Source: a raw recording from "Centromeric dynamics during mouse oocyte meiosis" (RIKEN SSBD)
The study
The collection holds confocal time-lapses of mouse oocytes in meiosis, made to follow SUMO, PIAS ligases, Sgo2 and PP2A at centromeres, and centromeric cohesion.

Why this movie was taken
It is one of several recordings of oocytes expressing tagged SUMO1, SUMO2 or SUMO3 in the conjugatable (gg) form; this one is SUMO3, going by the folder name. "NG" in the file name probably means the mNeonGreen tag, but this is not stated. Left panel: fluorescence, a maximum projection of 10 planes 2.7 µm apart, so depth is lost; green is tagged SUMO3, magenta is not named but is probably H2B-mCherry (chromosomes). Right panel: transmitted light, middle plane only. 0.085 µm per pixel, field 30 µm. 64 frames about 10 min apart, 0 to 629.9 min; 29 are missing and black. The stage at the first frame is not recorded, and no treatment is mentioned. Whole-field jumps are probably microscope re-centring. Images are smoothed, gamma 0.8, with fixed contrast per channel for this movie; a weak channel may show mostly background, and bleaching is uncorrected.

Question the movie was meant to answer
Where is tagged SUMO3 in the oocyte relative to the chromosomes, and does its distribution or level change over time?

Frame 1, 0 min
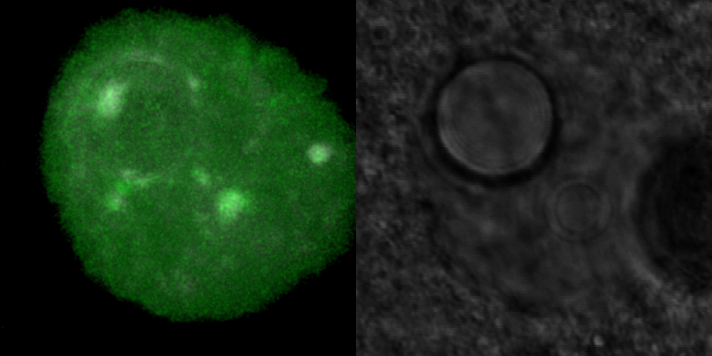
This is a fully grown or nearly grown mouse oocyte, still arrested in prophase I with its nucleus, the germinal vesicle, intact. Tagged SUMO3 fills a rounded compartment about 26 µm across and stops sharply at its edge, leaving the granular cytoplasm almost dark, so the envelope still separates the two. Transmitted light shows a smooth nucleolus about 10 µm wide and a smaller round body nearby.

SUMO3 is a small modifier that E1, E2 and E3 enzymes, including PIAS ligases, attach to lysines through its C-terminal diglycine; SENP proteases remove it. The gg form is ready for conjugation, but the signal cannot distinguish free from conjugated SUMO3. Here the diffuse nuclear pool is probably a mixture of both.

SUMO3 is also concentrated in several patches and a thin arc along the nucleolar rim. Some overlap the probable H2B signal and are likely perinucleolar heterochromatin, where mouse centromeres often cluster. The bright patch over the smaller body could instead be a nuclear body, since the projection hides depth.

If meiosis resumes, envelope breakdown should release the nuclear pool and the chromosomes should condense. The recording can then test whether SUMO3 stays on chromosomes, and whether it gathers at centromeres.

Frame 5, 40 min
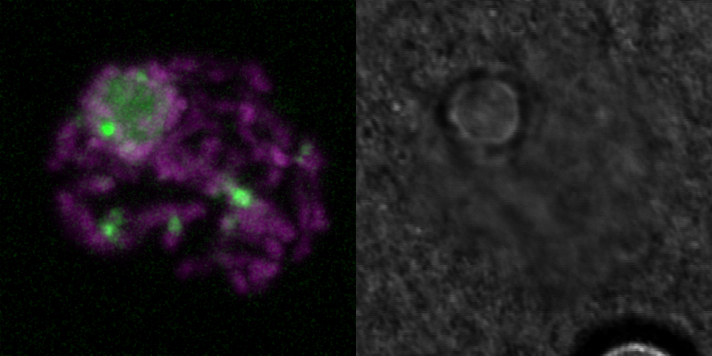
The oocyte has resumed meiosis: its nuclear envelope broke down between 20 and 40 min. Up to 20 min tagged SUMO3 was held inside a sharp nuclear boundary, and its diffuse level there rose by roughly 45%, probably through continued synthesis and import. By 40 min the diffuse pool and the boundary in transmitted light are gone. CDK1 activation normally drives this step. The freed SUMO3 probably spread through the much larger cytoplasm, diluting it to near background, though deconjugation may contribute.

Chromatin, marked by the probable H2B signal, now forms condensing strands and a shell around the nucleolus. Condensation, and the loss of the overlying SUMO3 haze, both make it stand out.

The nucleolus has shrunk from about 9 to 6 µm, mostly since 20 min, and is apparently disassembling; the smaller body is no longer visible. SUMO3 now fills this nucleolar remnant evenly, where before it looked darker than the nucleoplasm, and persists in a few compact foci on or beside chromatin. This retained fraction is probably conjugated or tightly bound. In other work SUMO occupies both the nucleolus and pericentromeric heterochromatin of maturing mouse oocytes (PMC9194678), so the foci could be clustered centromeres, but no centromere marker confirms that.

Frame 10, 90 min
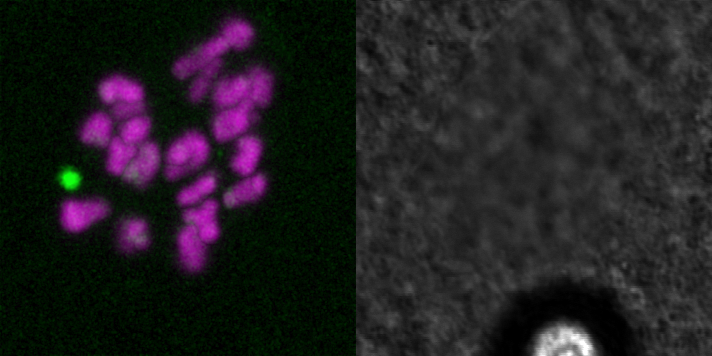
The oocyte has moved into prometaphase I: its chromatin strands have compacted into separate, short, thick bodies, probably bivalents, already distinct by 70 min. Condensin and CDK1 activity normally drive this. The brighter probable H2B signal fits denser packing.

The nucleolus has nearly finished disassembling. Its SUMO3-filled remnant, about 6 µm wide at 40 min, became a round body of about 3 µm at 50 min, lying over the small remnant in transmitted light. The round SUMO3 body beside the chromosomes at 70 and 90 min, about 2 µm wide, is most simply the same remnant, still shrinking and growing brighter as it compacts. A coalesced nuclear body is less likely. Smooth, granule-poor cytoplasm remains around the chromosomes, a region where the spindle probably assembles, though no microtubules are labelled.

Elsewhere SUMO3 was redistributed. At 50 min it sat in many small foci among the chromatin; by 70 min it was reduced to weak patches, several at chromosome ends, and these are fainter still at 90 min. Mouse centromeres lie near chromosome ends, so the patches could be pericentromeric. Diffuse cytoplasmic signal rose about fourfold from its very low level at 40 min, which fits desumoylation or release, though new synthesis and bleaching may also contribute.

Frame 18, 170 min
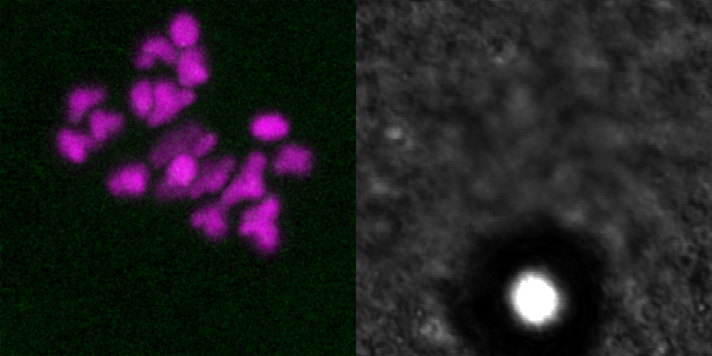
The oocyte is still in prometaphase I: its bivalents have moved relative to one another and shortened into compact, often triangular or V-shaped bodies, but they have not formed a plate. Condensin-driven compaction continues, and early spindle microtubules are probably pushing and turning the chromosomes. They still span about 20 µm, with no single line of alignment, which fits the slow, centrosome-free spindle assembly known in mouse oocytes. The fainter, broader chromatin near the centre is probably out of focus in depth.

SUMO3 on the chromosomes has fallen to near background, with only one faint patch left on a central bivalent. The round 2 µm body, probably the last of the nucleolus, is gone too. It may have dissolved, been desumoylated, or drifted out of the imaged volume. Bleaching alone is an unlikely explanation for so complete a loss, because the diffuse cytoplasmic signal did not fall meanwhile but rose slightly above its 90 min level. Release of SUMO3 from chromatin and nucleolus into the cytoplasm would fit, although new synthesis could add to it. Tagged SUMO3 shows no general centromeric enrichment now, though a small conjugated pool could remain below detection.

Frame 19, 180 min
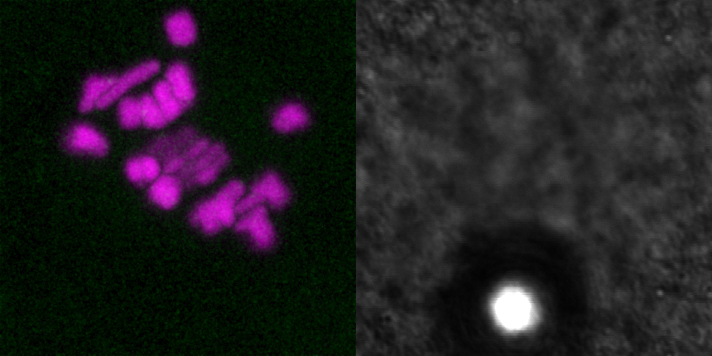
The oocyte's bivalents are being reoriented and stretched, probably because spindle microtubules have begun to pull on them from opposing sides. Within 10 min several of the compact or V-shaped bodies have given way to straight rods lying side by side. The thinnest is about 6.5 µm long, and the fainter rods near the centre run roughly parallel to it. A bivalent pulled from both ends, with cohesin still holding its arms together, would look like this, though rotation into the imaging plane could add to the effect.

Most chromosomes now form a loose diagonal band, with that rod and the central ones lying across it, which hints at a developing spindle axis. Other rods point elsewhere and two bivalents lie well apart, so this is still prometaphase I, not a metaphase plate.

SUMO3 remains at background. One or two paler specks on chromosomes barely exceed noise, so reorientation proceeds without clear centromeric enrichment of tagged SUMO3.

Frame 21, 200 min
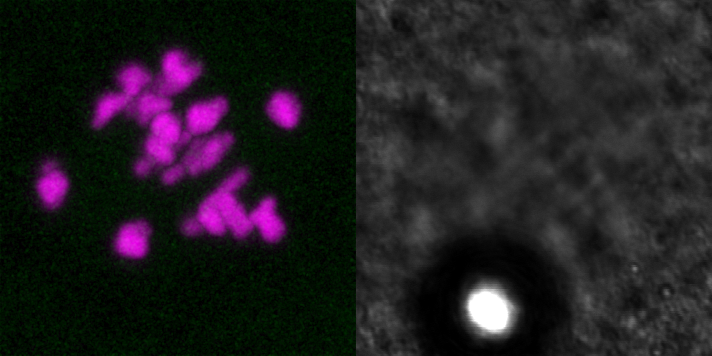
The oocyte is still searching for stable chromosome attachments in prometaphase I: its bivalents have been rearranged within 20 min rather than settling onto a plate. The thin stretched rod and the neat row of parallel rods have given way to a crowded central cluster of mixed orientations. A few elongated bivalents there still share a rough direction. This weakens the earlier hint of a spindle axis, since tension across those bivalents was either transient or partly an effect of viewing angle. In other mouse oocyte studies, Aurora kinase activity repeatedly releases incorrect kinetochore attachments, which could explain such turnover here.

Congression is also incomplete. The bivalent that lay apart beyond the upper group seems to have joined the others, while two on the opposite flank now lie isolated, and one on the far side remains apart. The chromosomes still span about 20 µm.

Tagged SUMO3 stays at background, and the pale specks have not strengthened into centromeric foci.

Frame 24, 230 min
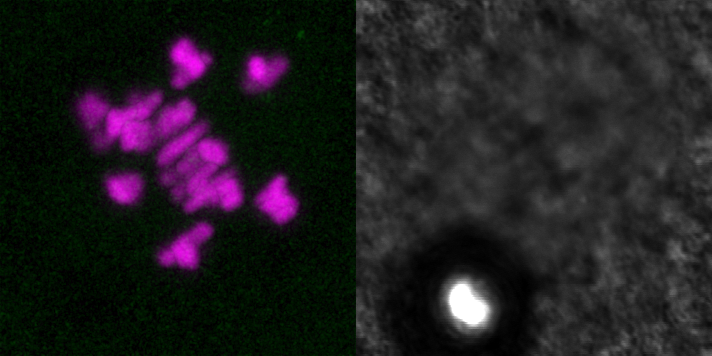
The oocyte is beginning to bi-orient its chromosomes on what looks like a bipolar spindle. Since 200 min, the crowded central bivalents have become a row of parallel rods, one about 5 µm long and thin, lying across a band roughly 16 µm long. Opposing microtubule pull on homologous kinetochores, resisted by arm cohesion, probably produces this stretch and shared orientation. The few elongated bivalents at 200 min already pointed this way, so the earlier doubt about a spindle axis now looks too strong.

Congression remains incomplete, so this is late prometaphase I at most. Five bivalents lie apart, on both flanks of the band, and are mostly compact or triangular rather than stretched. They probably lack stable bipolar attachment, although end-on viewing could also make a bivalent look compact.

Tagged SUMO3 remains at background on both aligned and outlying bivalents, so the apparent onset of tension brings no detectable centromeric accumulation. One faint cytoplasmic speck away from the chromosomes barely exceeds noise.

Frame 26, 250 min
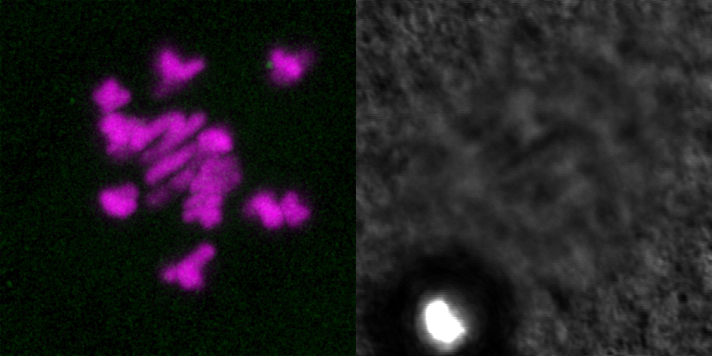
The oocyte is keeping its central bivalents under what is probably bipolar tension, but its outlying bivalents are not congressing. The parallel rods persist through 250 min, some about 5 µm long, and faint matching streaks appear in transmitted light within the granule-poor region. Their persistence strengthens the case for a spindle axis, unlike the brief alignment at 180 min.

The outlier farthest out along the rods' direction has moved about 3 µm farther from the band, so it is probably near a spindle pole. Spindle elongation or poleward pulling could carry it there. Another outlier changed from a compact body into a two-lobed shape about 5.5 µm long. It may be a bivalent stretching or rotating into view, or two overlapping bivalents coming apart; this alone does not show homolog separation. At one end of the band, a bivalent now stands out more clearly.

Tagged SUMO3 remains at background, apart from one speck at the edge of the farthest outlier. It was absent 10 min earlier, so centromeric recruitment cannot be claimed.

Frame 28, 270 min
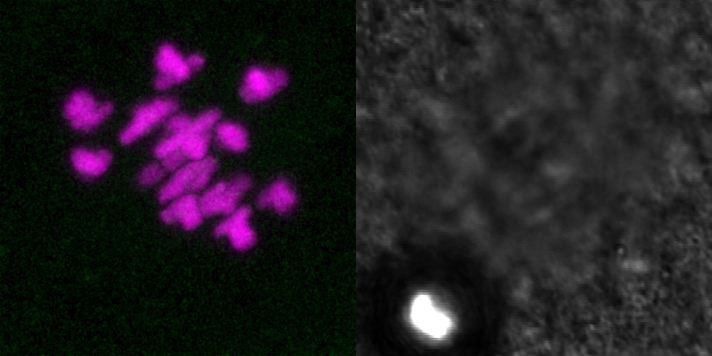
The oocyte is now congressing some of its outlying bivalents while the central ones stay under probable bipolar tension. Parallel rods persist, one about 6 µm long, so the inferred spindle axis has held for 40 min. The outlier thought to be near a pole has reversed, moving roughly 3-4 µm closer to the band, mostly after 260 min. It was therefore not stranded, and the 250 min view that outliers were not congressing was premature. Kinesin-driven transport along microtubules or capture by the opposite pole could bring it in.

Near one end of the band, the two-lobed body has separated into what are most simply two neighbouring bivalents rather than one stretched bivalent or parting homologs, and another outlier has probably joined the band. On the opposite flank, compact bivalents remain apart, one farther out than before, so this is still late prometaphase I.

Tagged SUMO3 stays at background. The speck on the far outlier was gone by 260 min, so it did not mark lasting centromeric recruitment.

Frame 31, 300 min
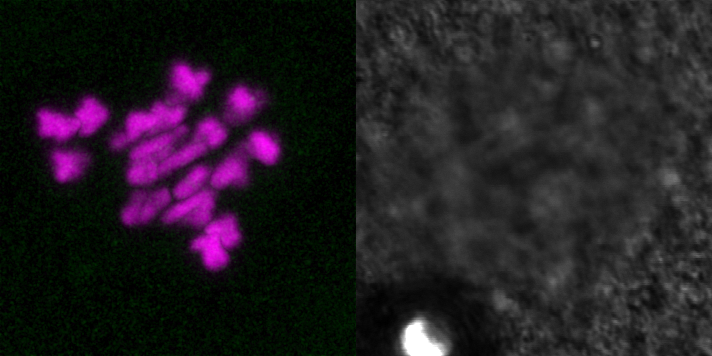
The oocyte is putting more of its bivalents under probable bipolar tension without gathering them into a plate. The mixed, overlapping central cluster has opened into slender parallel rods, the clearest about 5 µm long or slightly more. Homologous kinetochores are probably pulled toward opposite poles while arm cohesion holds each bivalent together. The spindle axis inferred from these rods has now persisted for about 70 min, tilting only slightly.

Congression has made little net progress. One flank carries three compact bodies where there were two, one of them farther out, and compact bivalents also remain on the other flank. Either a bivalent left the band, or two previously overlapping ones separated; 30 min is too long to follow each one. The chromosomes still span about 20 µm and the rods are staggered along the axis, so alignment and congression are advancing separately in late prometaphase I.

Tagged SUMO3 stays at background, including at the ends of stretched bivalents, where centromeric enrichment would be expected.

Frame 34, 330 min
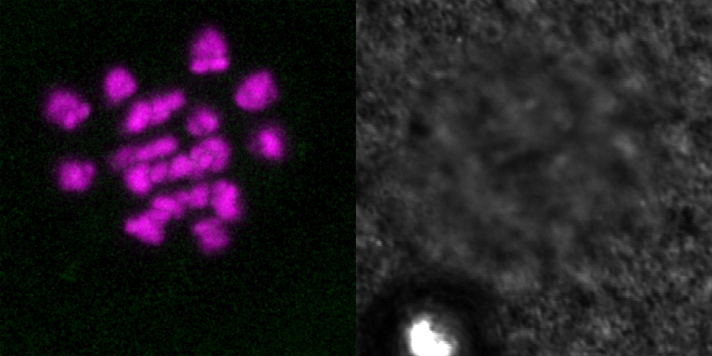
The oocyte is still in prometaphase I, redistributing its bivalents across the spindle region instead of gathering them at an equator. Crowded neighbours have moved apart: the adjoining pair on one flank has opened up, clear gaps separate the central rows, and more compact or rounded bodies surround the band. Microtubule pushing and kinetochore turnover probably drive this spreading, though 30 min is too long to follow each bivalent.

Several slender rods have given way to shorter, thicker bodies, some lined up in beaded chains. The chains probably combine bivalents lying end to end or overlapping in projection, so they need not show stretching or homolog separation. The remaining rods keep a shared direction, tilted about 10° from before, so the inferred spindle axis persists. However, the 300 min gain in bipolar tension does not look stable, although chromosome rotation could also shorten the rods.

Tagged SUMO3 now follows the chromosomes very faintly: its average excess over the surrounding cytoplasm is about 40% above the flat level of 170-300 min, and it traces the central rods. This is too weak to exclude spill-over from the chromatin channel, and it shows no centromeric concentration.

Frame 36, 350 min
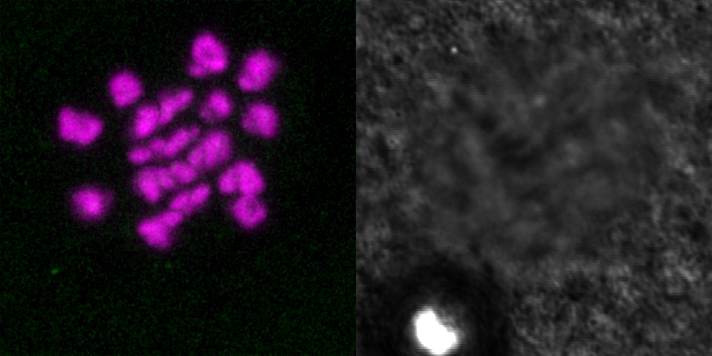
The oocyte appears to be turning its spindle as a unit while its bivalents remain in prometaphase I. Outliers on opposite flanks swing in opposite senses around the group, and the central rods tilt the same way, so the chromosome set has rotated roughly 10-15° in 20 min. A refractile droplet several micrometres wide nearby barely shifts, so this is unlikely to be the whole oocyte rolling. The droplet is probably oil left by injection, since lipid droplets in mouse oocytes are only about 0.5 µm wide (PMC4920167). Cytoplasmic actin or pushing by spindle microtubules could drive the turn. The shared motion suggests that outlying and central bivalents belong to one connected spindle.

Within the group, the beaded chains broke into separate rods and compact bodies by 340 min, supporting the view that they were several bivalents in line. Some are end to end again by 350 min, while one part joined the flank cluster. Outliers persist and there is no plate, so congression has not clearly advanced.

The very faint SUMO3 signal along the chromosomes is unchanged, with no clear focus at their ends; the one distinct speck lies well away in the cytoplasm.

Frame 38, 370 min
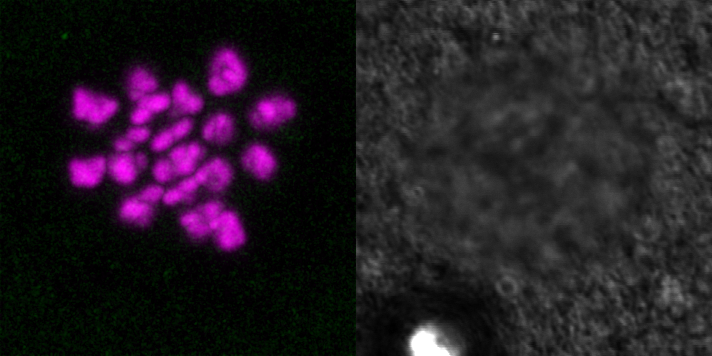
The oocyte's bivalents have swung back within the spindle region while the stretched ones have kept their direction, so prometaphase I continues. Outliers on all sides are displaced by roughly 20° in one sense, opposite to the 10° turn that ended at 350 min, which leaves them about 10° behind their 330 min positions. Several central bivalents can plausibly be matched to the same swing. Yet the slender rods, some 4-5 µm long, still point within a few degrees of their 350 min direction. The 350 min idea of a spindle turning as one rigid unit is therefore too simple.

The reversal argues against steady circulation and favours a back-and-forth swing. Opposing pull toward fairly stable poles could hold each bi-oriented bivalent along the spindle axis while microtubule pushing or cytoplasmic flow rocks the chromosomes around it. Following individuals across 20 min is uncertain, however.

The central rods are still staggered, and compact or two-lobed bivalents remain on both flanks. The chromosomes span about 18 µm, so congression has not clearly advanced. The very faint SUMO3 trace along the chromosomes is unchanged, and rod ends are not enriched.

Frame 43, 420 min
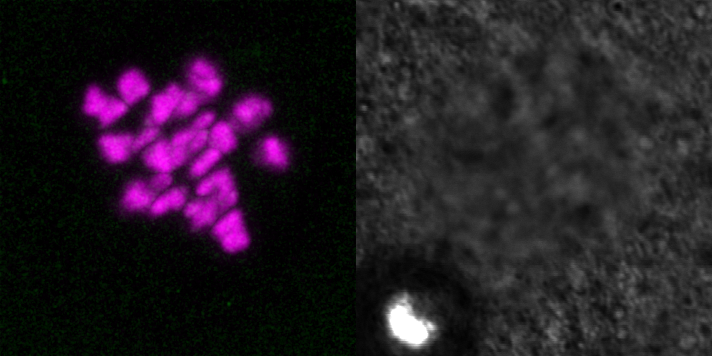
The oocyte is drawing its bivalents closer together along the inferred spindle axis, so congression is advancing, although it remains in prometaphase I. The set has narrowed from about 18 to 14 µm along that axis while staying near 18 µm across it. The swinging seen by 370 min has largely stopped: the outlying bivalents keep their order around the group. Two on one flank and one on the other have moved about 1.5-3 µm inward, and the cluster at one end of the band has closed up to its neighbours. Transport along microtubules, or more balanced pull on paired kinetochores, could produce this.

The central rods shortened or overlapped at 380 min, were clearly slender again at 390 min, and are now tightly packed. Their shared direction persists, supporting stable poles even while individual bivalents shift. One bivalent has instead drifted about 1.5 µm outward and others still flank the band, so there is no plate, and no homolog separation is visible.

Tagged SUMO3 along the chromosomes has strengthened, to nearly twice its 170-300 min level, while the cytoplasm has grown dimmer. It is still faint and spread over whole bivalents rather than confined to centromeres, but it suggests that SUMO3 is being re-attached to chromatin or its bound proteins.

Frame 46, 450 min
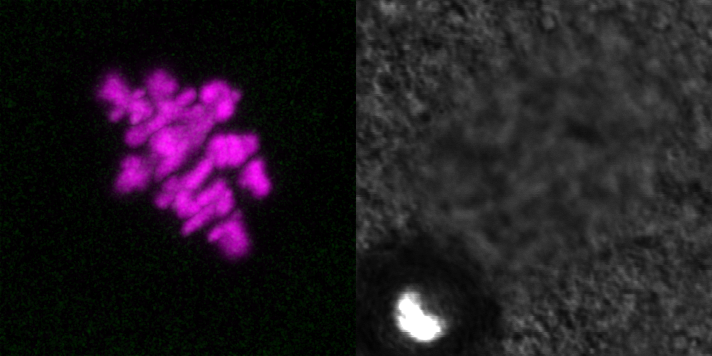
The oocyte is congressing its bivalents steadily, compressing them along the inferred spindle axis into a loose, plate-like band seen roughly from the side. The set has narrowed from about 14 to 12 µm along that axis, while its length across it stays near 18 µm, so this is directed alignment rather than general clustering. Two outliers on one flank have apparently moved about 3 µm inward, one of them now abutting the band, and compact bodies on the opposite flank have probably been incorporated too.

More bivalents lie as parallel rods, many about 4-5 µm long, consistent with balanced pull on homologous kinetochores resisted by arm cohesion. One longer strand could be two bivalents overlapping. The band is still staggered, and compact or triangular bivalents remain on both flanks, so this is late prometaphase approaching metaphase I, without visible homolog separation.

Tagged SUMO3 has risen further on the chromosomes, to a little over twice its 170-300 min level. The probable H2B signal has grown far less, so fixed spill-over cannot explain it. SUMO3 covers bivalents broadly, in line with endogenous SUMO-2/3 found on mouse chromosomes before and at metaphase I (PMC11496499).

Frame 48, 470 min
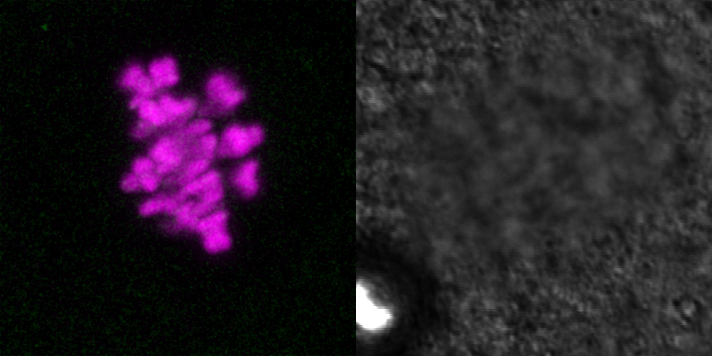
The oocyte is turning its whole chromosome set, and alignment has not improved, so it remains in late prometaphase I. The loose band and the stretched rods lying across it have both rotated about 10-20° in the same sense. At 370 min bivalents swung while the rods kept their direction; here bi-oriented bivalents and poles probably turned together as one spindle. The large refractile droplet, probably injected oil, also shifted several micrometres in a compatible direction, so rolling of the whole oocyte could contribute.

Exchange at the flanks continues: the compact bivalent on one side now touches the band, while on the other side two bodies that abutted it are separated by clear gaps. The set keeps its width of about 12 µm along the spindle axis, so earlier congression has been held but not extended. Unstable attachments could explain the exchange, although rotation may also expose gaps. No homolog separation is visible.

Tagged SUMO3 stays on the chromosomes at about two and a half times its 170-300 min level, spread unevenly along bivalents without a consistent place at their ends. One small speck lies far away in the cytoplasm.

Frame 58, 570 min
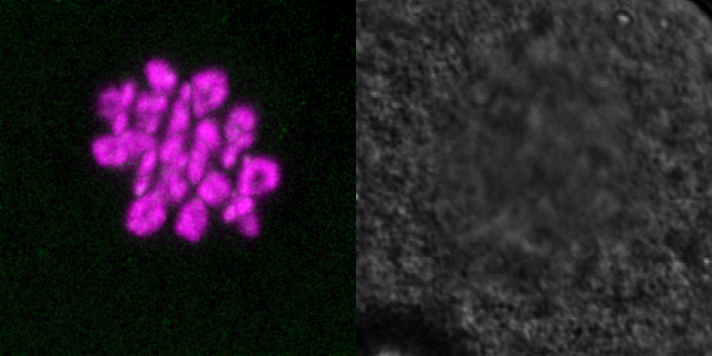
The oocyte tightened its plate-like band, then presented it as a rounded array, still without separating homologs. By 490 min the outliers had joined or closed up to the band, which stayed about 10 µm thick through 520 min, close to metaphase I.

By 570 min the set measures about 15-16 µm both ways, and the rods have turned by roughly 45° since 470 min. Bivalents now overlap less, and one is a clear ring, probably homologs joined by chiasmata on both arms. Roughly 18-20 bodies can be counted, near the 20 intact bivalents expected in mouse. The granule-poor spindle region, about 25 by 16 µm and elongated along the rods up to 520 min, now looks shorter, about 20 by 16 µm. Spindle tilt showing the plate obliquely would explain both changes, though some renewed scattering is possible. The oocyte's edge now enters the field, perhaps from spindle migration, though re-centring prevents certainty.

Tagged SUMO3 has continued to accumulate on the bivalents, to nearly four times its 170-300 min level, while probable H2B rose much less. From 480 min bright spots also appear at the tips of a few bivalents, including the end of a stretched rod at 520 min. Mouse kinetochores lie there, so centromeric SUMO3 is plausible on these few, but most tips lack it. The cytoplasm begins to brighten too.

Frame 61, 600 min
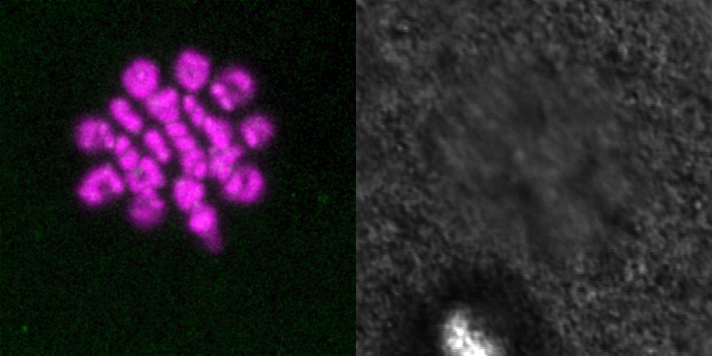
The oocyte is holding its bivalents in metaphase-like order, probably with the spindle tilted toward the viewer so that the plate is seen obliquely. About ten larger bodies, several of them open rings, now circle ten smaller rods and beads. That makes roughly 20, matching the intact bivalents expected in mouse, so homologs have not separated.

The rods swung about 25-30° by 580 min while the outer circle barely moved, then tilted further the same way as the circle appeared to shift the opposite way. A change in spindle tilt would redirect the projected rods like this and shorten them, and many are now only 3-4 µm long. The granule-poor spindle region has become nearly round, about 18 by 16 µm, as expected if the spindle is viewed closer to end-on. The renewed scattering suspected at 570 min is therefore less likely. Weak stretching of the peripheral bivalents, reported in oocytes short of KIF11 (PMC12457643), could also leave rings outside and rods inside. The oocyte's edge has left the field, so spindle migration gains no support.

Tagged SUMO3 now outlines nearly every bivalent, at over four times its 170-300 min level, with brighter patches on several rods and where bivalents meet. Its spread over arms argues against purely centromeric binding. The cytoplasmic level is rising as well.

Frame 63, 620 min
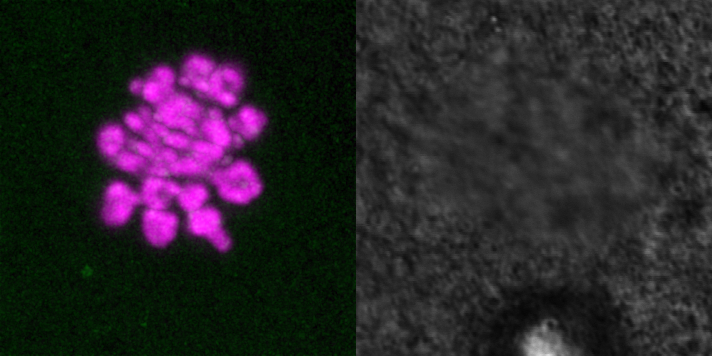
The oocyte is still in metaphase I with its homologs joined, and its spindle has probably tilted again relative to the viewer. The central rods have swung about 30-35° while most outer bivalents stayed near their places, and the set has narrowed from about 16 to 14 µm, roughly along the rods' new direction. The granule-poor spindle region has lengthened slightly along that same direction. A plate turning partly toward edge-on would do this and increase the overlap among central bivalents, although some real congression could contribute. The large droplet, probably injected oil, also moved about 6 µm relative to the chromosomes, so the oocyte may have rolled or the spindle shifted within it.

Ring bivalents persist and no two chromosome groups have parted, nearly 10 h after envelope breakdown. Three sibling SUMO3 oocytes had separated their homologs by about 8.5 h, so this one is late; checkpoint signalling could be delaying it, but is not measured.

Tagged SUMO3 on the bivalents holds its raised level, over four times that of 170-300 min, with brighter patches at some ends and junctions that cannot be assigned to centromeres. Meanwhile the cytoplasm has brightened by about half in 20 min, so new synthesis or release is adding diffuse SUMO3, unless autofluorescence or detector drift contributes. The clearest speck is in the cytoplasm.

